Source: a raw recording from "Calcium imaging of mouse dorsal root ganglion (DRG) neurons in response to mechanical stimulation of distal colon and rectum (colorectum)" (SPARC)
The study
The authors keep mouse colorectum, spinal nerves and T12 to S1 ganglia connected ex vivo in warm Krebs solution, apply mechanical and chemical stimuli to the colorectum, and map which DRG neurons respond to each.

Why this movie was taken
It is one of many recordings, made to survey colorectal sensory neurons across spinal levels. It shows the L2 ganglion of mouse 20200825 (zymosan group). VGLUT2 neurons express GCaMP6f (brighter when calcium rises); widefield. The stimulus, inferred from the file name, is probably graded colorectal distension (15 to 60 mmHg); onset times are not recorded. Only a small share of a ganglion's neurons serve the colon. Left: fluorescence as deposited, reduced in size. Right: the same field aligned, showing each spot's rise over baseline relative to its surroundings (black none, white 6%), lightly smoothed; it hides field-wide changes, and focus shifts, movement or debris can light it up. Rings or crescents during shifts are probably dust. 175 frames, one in 7 of 1225, so brief events can be missed. No time stamps (complete recordings in the series last about 30 to 35 s); scale unknown.

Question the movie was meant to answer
Do any neurons in this ganglion change their calcium signal during the recording, and if so which, when and for how long?

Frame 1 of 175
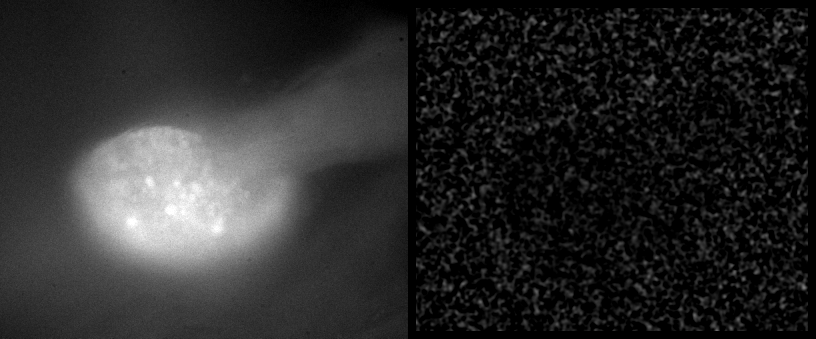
The L2 ganglion holds the cell bodies of sensory neurons, whose single axon splits into one branch toward the periphery and one toward the spinal cord. A small minority of these neurons reach the colorectum. When distension stretches the gut wall, mechanically gated channels in their endings depolarize them, and spikes travel along the axon. Where spikes invade the soma, voltage-gated calcium channels open, and GCaMP6f in the VGLUT2 neurons brightens within a fraction of a second, then fades over a second or so as calcium is cleared. The experiment asks which somata are recruited by what is probably graded distension; zymosan, used in other work to inflame the colon and sensitize its afferents, may have lowered their thresholds.

For now the ganglion appears to be at rest. Packed somata glow at baseline, a cluster in the middle and a few toward the lower edge more strongly than the rest, while the attached nerve or root is dim and uniform. Those bright cells probably express more sensor, lie nearer focus or hold higher resting calcium; brightness alone does not mean firing. The rise-over-baseline map shows only fine speckle, weaker over the ganglion where more light reduces noise, so no neuron stands out as active yet.

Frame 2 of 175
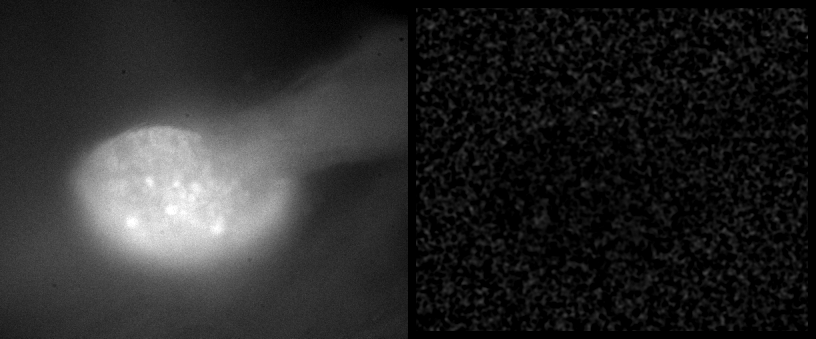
The ganglion stays at rest: no soma shows a calcium rise that stands apart from the noise. The interval is probably only about a fifth of a second, judging from the length of other recordings in the series. A spike burst invading a soma should begin to lift GCaMP6f within that time and stay visible over several following frames, because calcium is cleared more slowly than it enters. Instead, the same brightly labelled neurons hold their places and roughly their glow, and the rise-over-baseline map carries only speckle, fainter than before both over the ganglion and in the cell-free surroundings. A drop shared with tissue-free areas reflects imaging noise, not neurons falling silent.

Some small central somata look slightly less distinct, more likely from a small focus change than from calcium leaving many cells together. The colon is probably not yet distended, or its few L2 afferents are still below threshold.

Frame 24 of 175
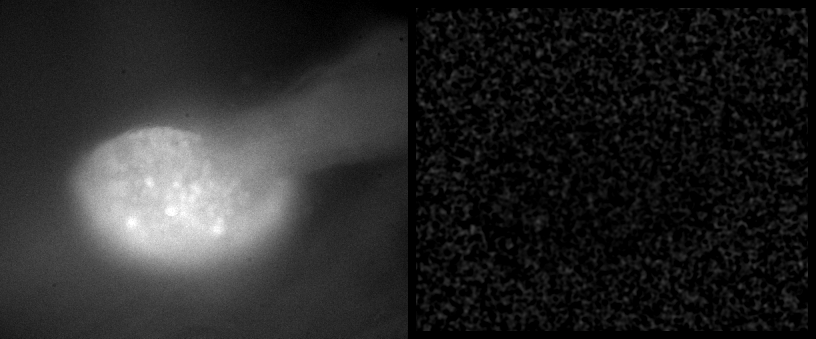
The ganglion is tugged slightly early in this stretch, but its neurons stay quiet: no soma shows a calcium rise that builds and then decays. At about frame 9, some 1.5 s into the recording (estimated from the length of other recordings), the whole ganglion slips abruptly toward its lower edge by well under a tenth of a soma's width, and it is still held there at frame 24. Such a sudden, held shift would fit a pressure step that stretches the colon and pulls on the nerve, and this kind of preparation has been distended in 5 s steps of 15, 30, 45 and 60 mmHg (PMC6513768). A stage or flow disturbance could look the same.

If this is the first step, slowly adapting low-threshold afferents should have kept somatic calcium raised across these frames, and none in view does. The faint patch over one bright soma near the lower edge stays below about 1% and could come from the shift itself. The whole field dims by about 2% or more, the tissue-free bath most of all, which is fading light or bleaching rather than calcium leaving cells. The steady somata also give no sign of lasting spontaneous activity, despite the zymosan treatment. Single spikes in blurred or deep cells could still escape detection.

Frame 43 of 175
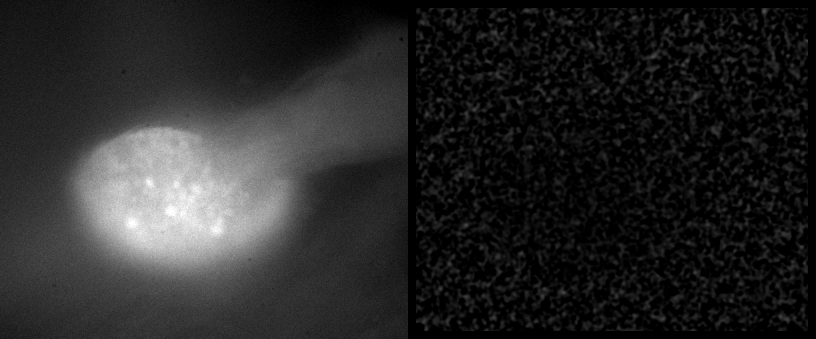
The ganglion relaxes and is then pulled again, more strongly, while its neurons remain silent. The first displacement is released at about frames 33 to 36, after roughly 4 to 5 s; the ganglion rests for about a second, and at frame 42 it slips once more toward its lower edge, already farther than before. A held shift of seconds, a release and a larger repeat fit rising steps of colonic pressure transmitted through the connected nerve, better than random drift would. The pressure itself is not recorded, so this stays an inference.

No soma carries a calcium rise through the release or into the new shift, and the weak patch over a bright soma near the lower edge does not grow. If these are distension steps, the first and mildest has passed without visibly recruiting any neuron in view. A low-threshold afferent firing steadily during it should have lifted its soma for several seconds. The strongly labelled somata therefore probably owe their brightness to sensor level, focus or resting calcium rather than to bursts. Afferents firing only a few spikes, or lying deep, could still be missed.

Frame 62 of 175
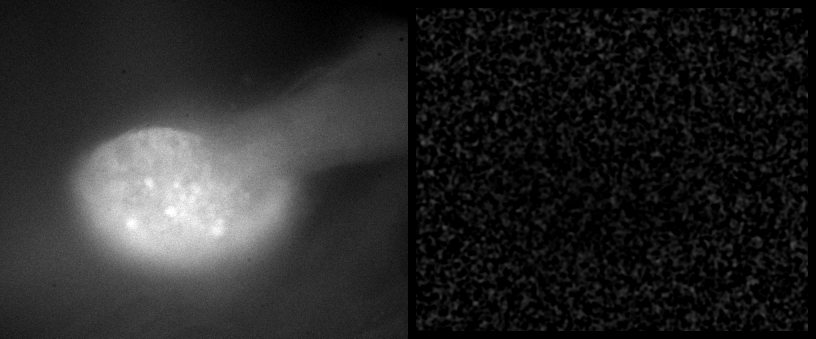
The ganglion is held in its second, larger displacement throughout this stretch, and its neurons still do not respond. Over roughly 3 to 4 s the tissue creeps a little farther toward its lower edge, to about a tenth of a soma's width, as a viscoelastic nerve or gut wall would under a constant pull. The strongly labelled central and lower cells keep their relative glow. Faint extra signal along the ganglion's lower rim goes with the displacement of a bright edge, and the stronger grains over the dim nerve and surroundings are noise from low light, not firing.

If this is a second distension step, it is long enough for slowly adapting afferents to load their somata with calcium, yet no soma builds a rise. A sustained rise of 2% or more in an in-focus soma should have stood out. Single spikes are harder to exclude: in other work each lifts the signal by usually more than 3% and fades within 1 to 2 s (PMC6513768), but blurred light from neighbouring cells would dilute that here. The silence therefore argues against sustained discharge more firmly than against sparse firing.

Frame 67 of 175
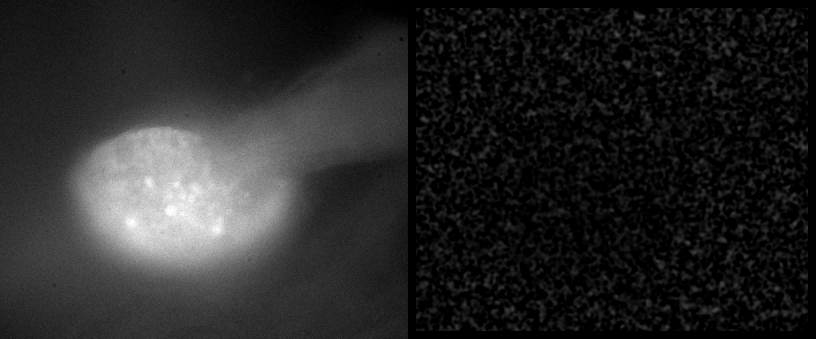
The ganglion begins to spring back at the end of this stretch, and no soma gains calcium above the noise. For most of the second the tissue stays in its second displacement, then at frame 67 about half of the shift is lost within a single step of the record. The pull has lasted about 25 frames, roughly 4 to 5 s, as long as the first. Two pulls of equal length, the second larger, would be expected from timed pressure steps and are harder to explain by wandering bath flow.

A neuron discharging through the pull should still hold raised calcium at the release, because GCaMP6f fades over a second or so, and none does. Even a short burst in an in-focus soma is unlikely here, though an isolated spike could be too small to detect. The speckle in the rise-over-baseline map rearranges from moment to moment without settling on a cell body. If the pulls are distension, the visible neurons have now stayed silent through two pressures.

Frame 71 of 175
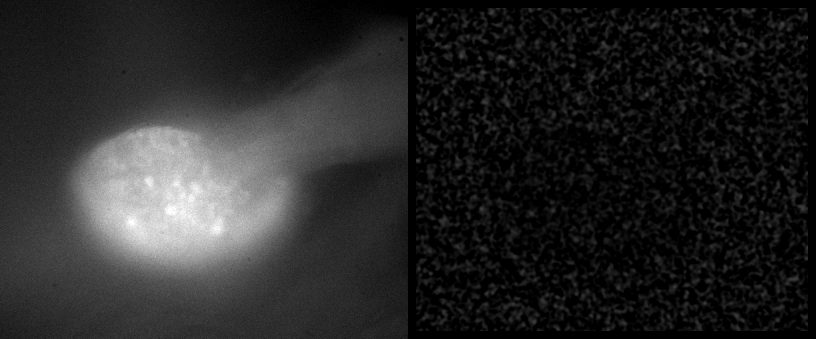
The ganglion finishes easing back to its rest position over roughly 0.8 s, and its neurons stay silent as it does so. The first half of the return was abrupt; the rest decays smoothly and is nearly complete by frame 71, like stretched tissue recoiling after a load is removed. In the rise-over-baseline map no grain stays over a cell body or grows there.

A neuron that had been firing when the pull ended should still hold raised calcium now, yet none does, so neither the held pull nor its release has visibly excited the in-focus somata. Resting calcium is therefore probably steady, with entry and clearance in balance. If the two pulls were distension steps, the neurons in view are either not colonic or were not driven to sustained firing at those pressures. Isolated spikes and deep cells remain untested.

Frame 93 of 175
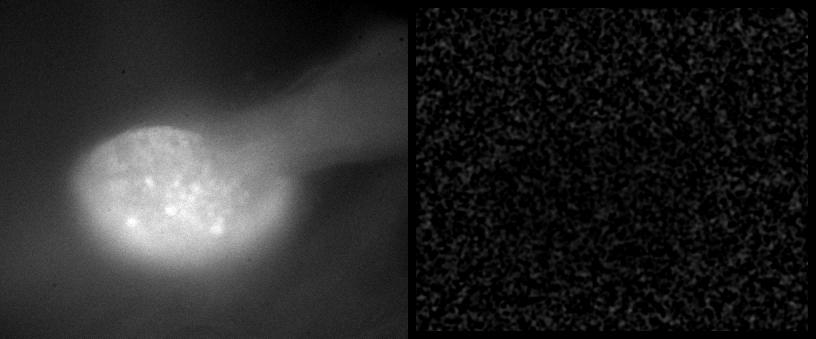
The ganglion rests without being pulled for roughly 4 s, and its neurons remain silent. The earlier pulls began about 33 frames apart, so a third at the same spacing would have started at about frame 75, yet the tissue stays where it is. The strongly labelled central and lower cells keep nearly the same glow, and no soma shows a rise that builds and decays. Small apparent changes in soma sharpness have no matching local signal and are no larger than image noise.

If the pulls report graded distension, a step may have been left out, the pressure may not have reached the colon, or the colon may have filled without tugging this nerve. The movie cannot separate these. Just over half the recording has now passed, and the rest period also shows no spontaneous bursting in the in-focus cells. Neurons serving skin or muscle would stay silent at any gut pressure, so quiet here need not mean that the colon's afferents are unresponsive.

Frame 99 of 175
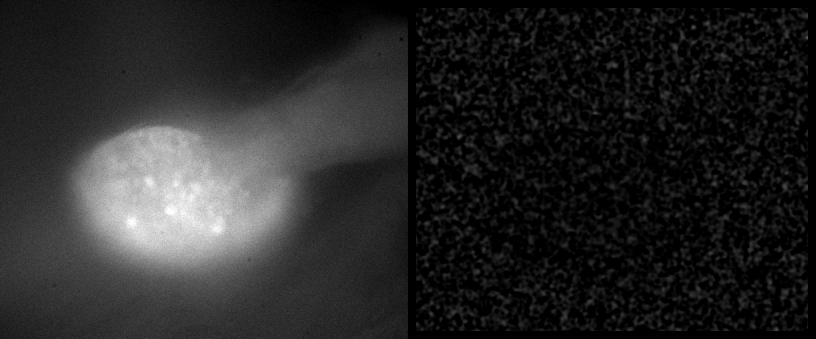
The ganglion stays in its rest position for roughly another second, and no soma gains calcium that outlasts the flicker. The strongly labelled central and lower cells keep their places and relative glow, and the rise-over-baseline map stays faintest over the cell bodies, with no grain persisting there. A short, thin streak in the last moment lies beyond the ganglion's upper edge, in the dim cell-free surroundings. The tissue is not moving at that moment, so the streak is probably noise or drifting debris, and it has no soma's shape.

A burst early in this window should still be fading at its end, so the in-focus neurons probably fired no strong burst. About 57% of the recording has now passed without a detectable response, including both earlier pulls on the ganglion. That fits neurons that serve other targets, or colonic afferents that the pressures so far have not driven to sustained firing.

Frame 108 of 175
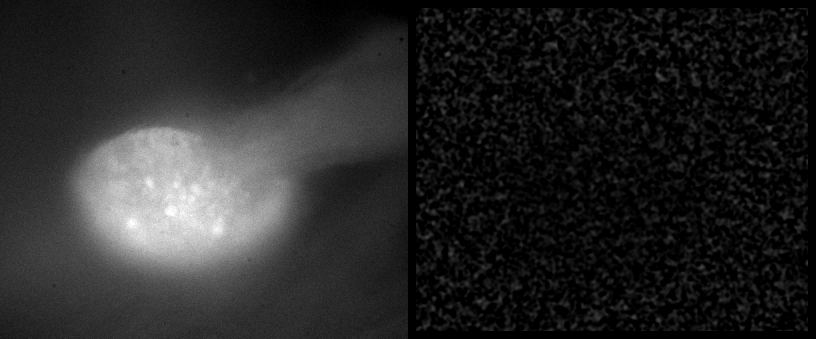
The ganglion rests for most of this stretch and is then pulled a third time, with no soma gaining calcium before the pull begins. Until frame 107 the tissue is still; at frame 108 it jumps toward its lower edge by most of the second pull's distance, within about a fifth of a second. This onset comes 66 frames after the second, twice the interval between the first two, so one step in a regular series appears to be missing. A timed stimulus explains that regularity better than drift.

The quiet stretch before the jump is about as long as a GCaMP6f transient takes to rise and largely fade, so a strong burst in an in-focus soma should have been caught. The streak beyond the upper edge has not persisted, which supports noise or debris. A few curved grains above the nerve lie where there are no visible somata and are not neuronal responses. Whether the new pull recruits any afferent cannot yet be judged, because calcium would only now be starting to rise.

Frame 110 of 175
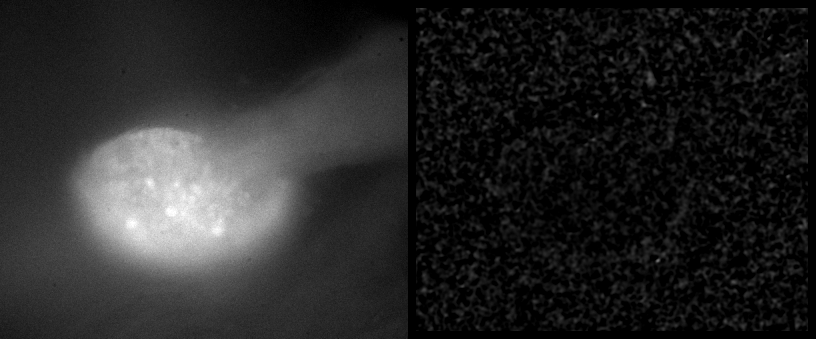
The ganglion completes its third abrupt shift and is now held farther toward its lower edge than at the start of either earlier pull, while its neurons show no calcium response over roughly the next 0.4 s. Pinpoints in the rise-over-baseline map coincide with fixed dark dust specks, which the alignment exposes as tissue slides beneath them. A faint curved band along the lower edge on the nerve side is what displacing a bright rim would produce. No comparable rise fills a soma.

Because colon, nerve and ganglion remain connected, and because this is the third and largest of a series of similar, regularly timed shifts, graded distension tugging the nerve is now the likeliest cause. If so, this would be the strongest stretch so far, and high-threshold afferents would be most likely to join in during it. The next second or two should show whether any does; persistent soma-shaped signals would support that.

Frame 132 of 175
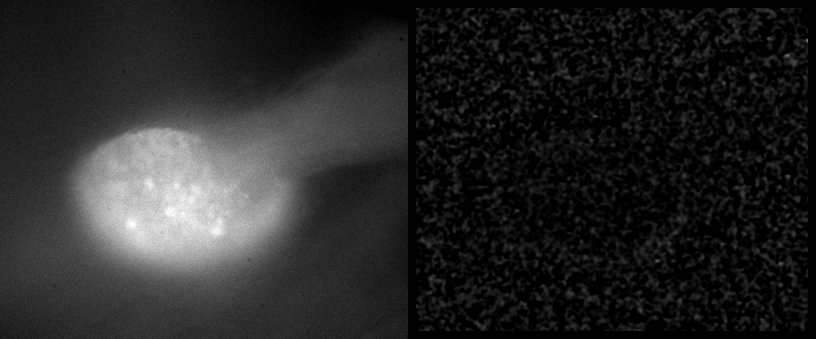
The ganglion is held in its third and largest displacement for roughly 4 s, creeping a little farther until it lies about an eighth of a soma's width from rest, and its neurons still do not respond. The pinpoints at the dust specks keep their places, and the lower rim brightens as the tissue shifts. Two bright somata near the lower edge gain about 1% in their cores while light just around them falls slightly. That is a sharpening of focus; calcium entry would have brightened the whole cell and its blur together.

If this is the strongest distension step, slowly adapting afferents, including high-threshold ones, should have kept calcium raised through this window, and no in-focus soma does. The tissue was evidently loaded long enough to creep, so too short a stimulus is not a likely reason for the silence. About three quarters of the recording has passed without a detectable response. The visible neurons probably serve other targets, or any colonic afferents among them fire too sparsely or lie too deep to be seen.

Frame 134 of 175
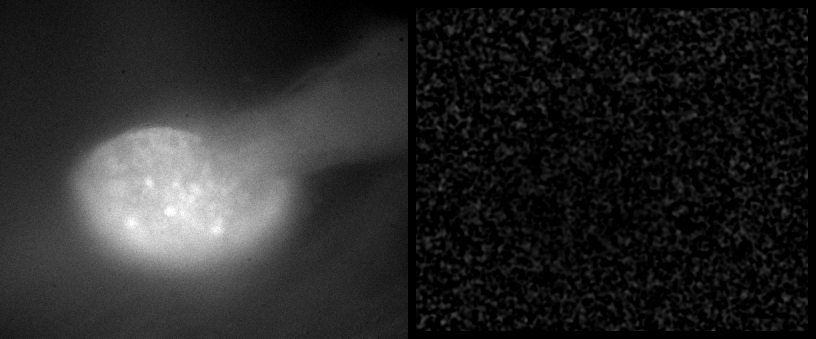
The ganglion is springing back from its third displacement, and its neurons show no calcium response over roughly the next 0.4 s. About half of the shift is lost at frame 133, and by frame 134 the pinpoints at the dust specks and the band along the lower edge are fading into speckle, although the tissue has not fully returned. The pull lasted about 25 frames, roughly 4 to 5 s, the same as the first two.

Three pulls of equal length and increasing size, each starting and ending abruptly, make a programmed stretch of the colon the best explanation, though colon pressure was not recorded. The refocusing of bright cells accompanies the recoil and needs no calcium entry. If this was the end of a distension step, the release has not been followed by firing so far, and no visible soma carries calcium left over from a discharge.

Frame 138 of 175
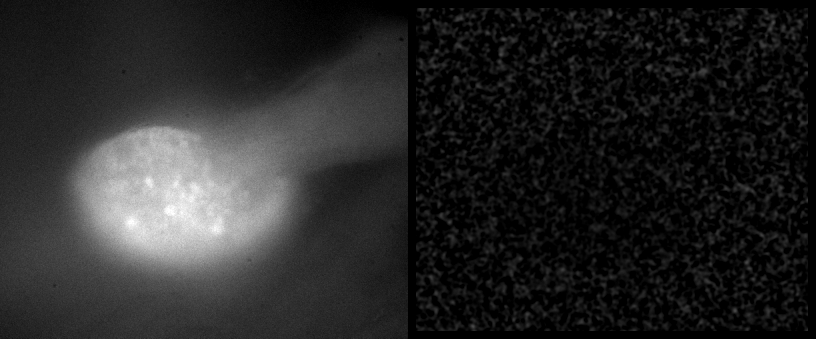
The ganglion completes its recoil over roughly 0.8 s, coming to rest near its earlier position by about frame 137, and no soma gains calcium above the noise. The rise-over-baseline map holds only shifting speckle, weakest over the cell bodies, and the two bright lower somata lose the slight extra sharpness they had while displaced. That return with position, not with a slower calcium decay, supports a change of focus.

If the recoil marks the end of a distension step, a neuron discharging at that moment should still be carrying raised calcium now, yet none in view does. This weakens the case both for sustained firing during the stretch and for a strong burst on release. About 79% of the recording has passed without a detectable response, and isolated spikes or deep cells could still be missed.

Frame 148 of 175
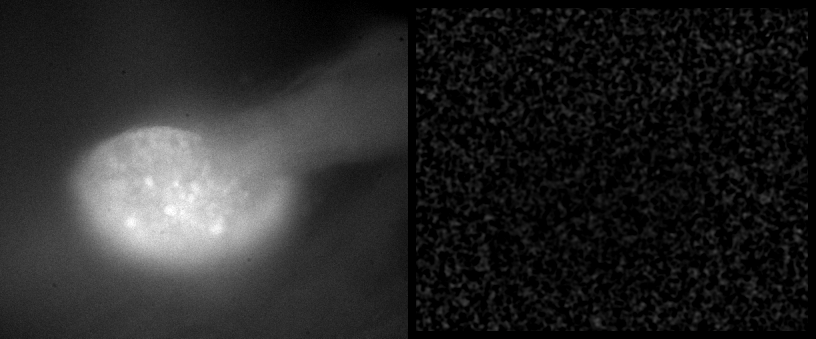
The ganglion rests near its earlier position, and its neurons did not visibly change over roughly the next 2 s: no soma gains calcium that builds and then decays. The brightest central and lower cells keep their places and relative glow, and the grains in the rise-over-baseline map rearrange from moment to moment without settling over a cell body. The tissue itself is still.

This window is long enough for a strong burst in an in-focus neuron to have raised GCaMP6f and largely faded, so a delayed discharge after the third pull ended is now unlikely. About 85% of the recording has passed without a detectable response. Since the ganglion was pulled three times in a way that fits graded distension, the likelier readings are that the visible neurons serve targets other than the colon or were not driven to sustained firing. Isolated spikes and deep cells remain possible.

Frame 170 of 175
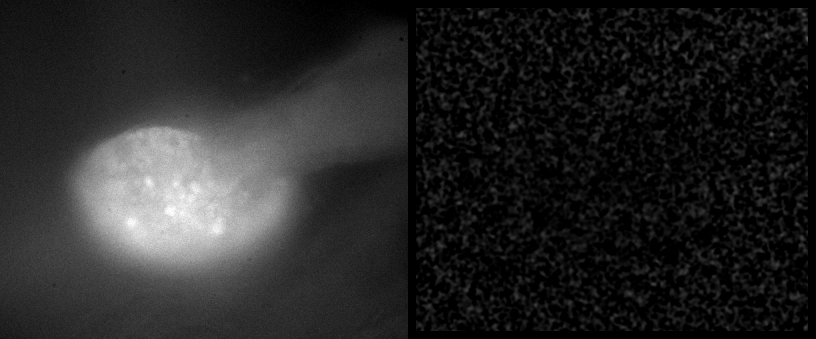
The ganglion's neurons stay at rest for roughly another 4 s, and no soma gains calcium that builds and decays. The bright central and lower cells keep their relative glow, and grains in the rise-over-baseline map never settle over a cell body. At about frames 159 to 163 the whole field dims, the ganglion by about 1%, the nerve by about 2.5% and the tissue-free bath by more than 3%. A drop strongest where there are no cells comes from the light reaching the camera, not from neurons losing calcium. The ganglion then drifts very slightly toward its lower edge, far less than in the three pulls and without their abrupt onset.

With about 97% of the recording past, the answer for this field is probably that no in-focus neuron fired a sustained discharge. If the three pulls were distension steps, the visible L2 neurons probably serve other targets or were not driven strongly enough to load their somata with calcium. The steady somata also show no lasting spontaneous activity, though without a control animal this says little about whether zymosan sensitized the colon's afferents. Isolated spikes and deep cells remain untested.

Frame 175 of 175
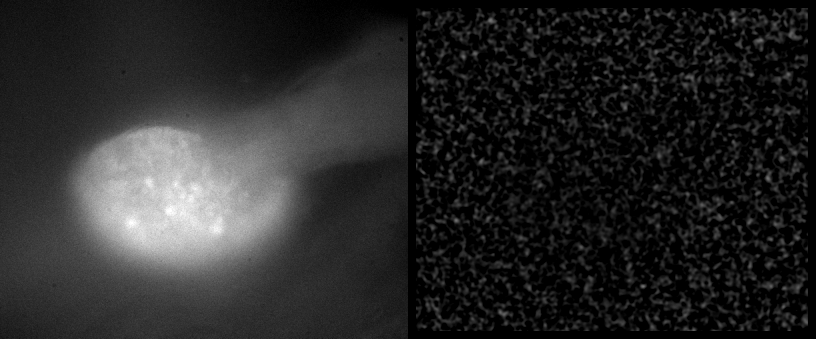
The ganglion's neurons end the recording as they began, at rest, with no soma gaining calcium over roughly the last second. The bright central and lower cells keep their places and glow. The speckle in the rise-over-baseline map strengthens in the last frame, but over tissue-free areas as well as cells, so it is noise, probably from lighter smoothing at the recording's end, as at its start.

No neuron in view showed a detectable, lasting calcium response. The main events were mechanical: three abrupt, reversible pulls of equal length and growing size, which probably report steps of colonic distension. Since few L2 neurons supply the colon, the in-focus cells may mostly serve other targets, or any colonic afferents among them may have fired too little to detect. Without a pressure record, this silence cannot show that L2 lacks distension-sensitive afferents or that zymosan failed to sensitize them. Isolated spikes and deep cells remain untested.

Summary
The L2 ganglion houses sensory neuron somata whose axons run to the periphery and spinal cord. When stretch excites an afferent's ending in the colon, spikes that invade its soma open calcium channels, and GCaMP6f in VGLUT2 neurons brightens, then fades within 1 to 2 s (PMC6513768). Here the neurons stayed at rest from frame 1 to 175 (roughly 30 to 35 s, judging from other recordings). The ganglion as a whole faded by about 4 to 5%, and the tissue-free bath by more, so this was light or bleaching; resting calcium was probably steady. The events were mechanical. The ganglion was pulled toward its lower edge three times, at frames 9 to 34, 42 to 66 and 108 to 132 (starting at roughly 1.5, 8 and 20 s). Each pull began and ended abruptly and lasted 4 to 5 s, and each was larger than the last, the third reaching about an eighth of a soma's width. No soma raised its calcium during a pull or after it. The pulls probably report graded distension transmitted through the nerve, but pressure was not recorded.

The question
No neuron in view showed a detectable, lasting calcium change, so there is no responder, onset or duration to report. For in-focus somata this is firm for sustained firing: a rise of about 2% held for a few seconds would have been found in nearly all of them. It is weaker for single spikes; a brief 3% transient would have been found in fewer than half, a 5% one in all. Signals at frames 110 to 132 marked dust, the ganglion's rim and slight refocusing of two bright lower somata. Overall the answer is partial, because deep cells, sparse spikes and slow field-wide changes could be missed. In retrograde tracing from the mouse distal colon, labelled neurons lay mainly at L6, with fewer at S1 and T13 to L1 (PMC11263295), so a silent L2 field is unsurprising. It does not show that L2 lacks colonic afferents or that they are insensitive.

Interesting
1. The pulls look like a stimulus record. Their length matches the 5 s steps of 15, 30, 45 and 60 mmHg used in this kind of preparation (PMC6513768), a second recording of this ganglion shows the same three at the same times, and a T12 recording labelled as distension shows four at the same spacing. The missing one here would fall at about frames 75 to 99, so the third step may have failed to reach the colon or to tug the nerve. I am sure of the movement and fairly sure of its cause. Recording colon pressure and video alongside the ganglion would test this.

2. A few somata stayed much brighter than their neighbours without fluctuating. They may express more sensor, lie nearer focus or hold higher resting calcium. The pattern is certain; its cause is not. A ratiometric calcium dye, a co-expressed reference fluorophore and focal stacks would separate these.

3. Neurons showed no obvious spontaneous bursting despite zymosan treatment, and repeated pulling on the ganglion excited none visibly. Any sensitization may be confined to colonic endings, or to cells not in view. Confidence is low from one short recording. Retrogradely labelling colonic neurons, imaging longer at full frame rate, comparing controls, and ending with nerve stimulation or high potassium to confirm that the cells can respond would test this.

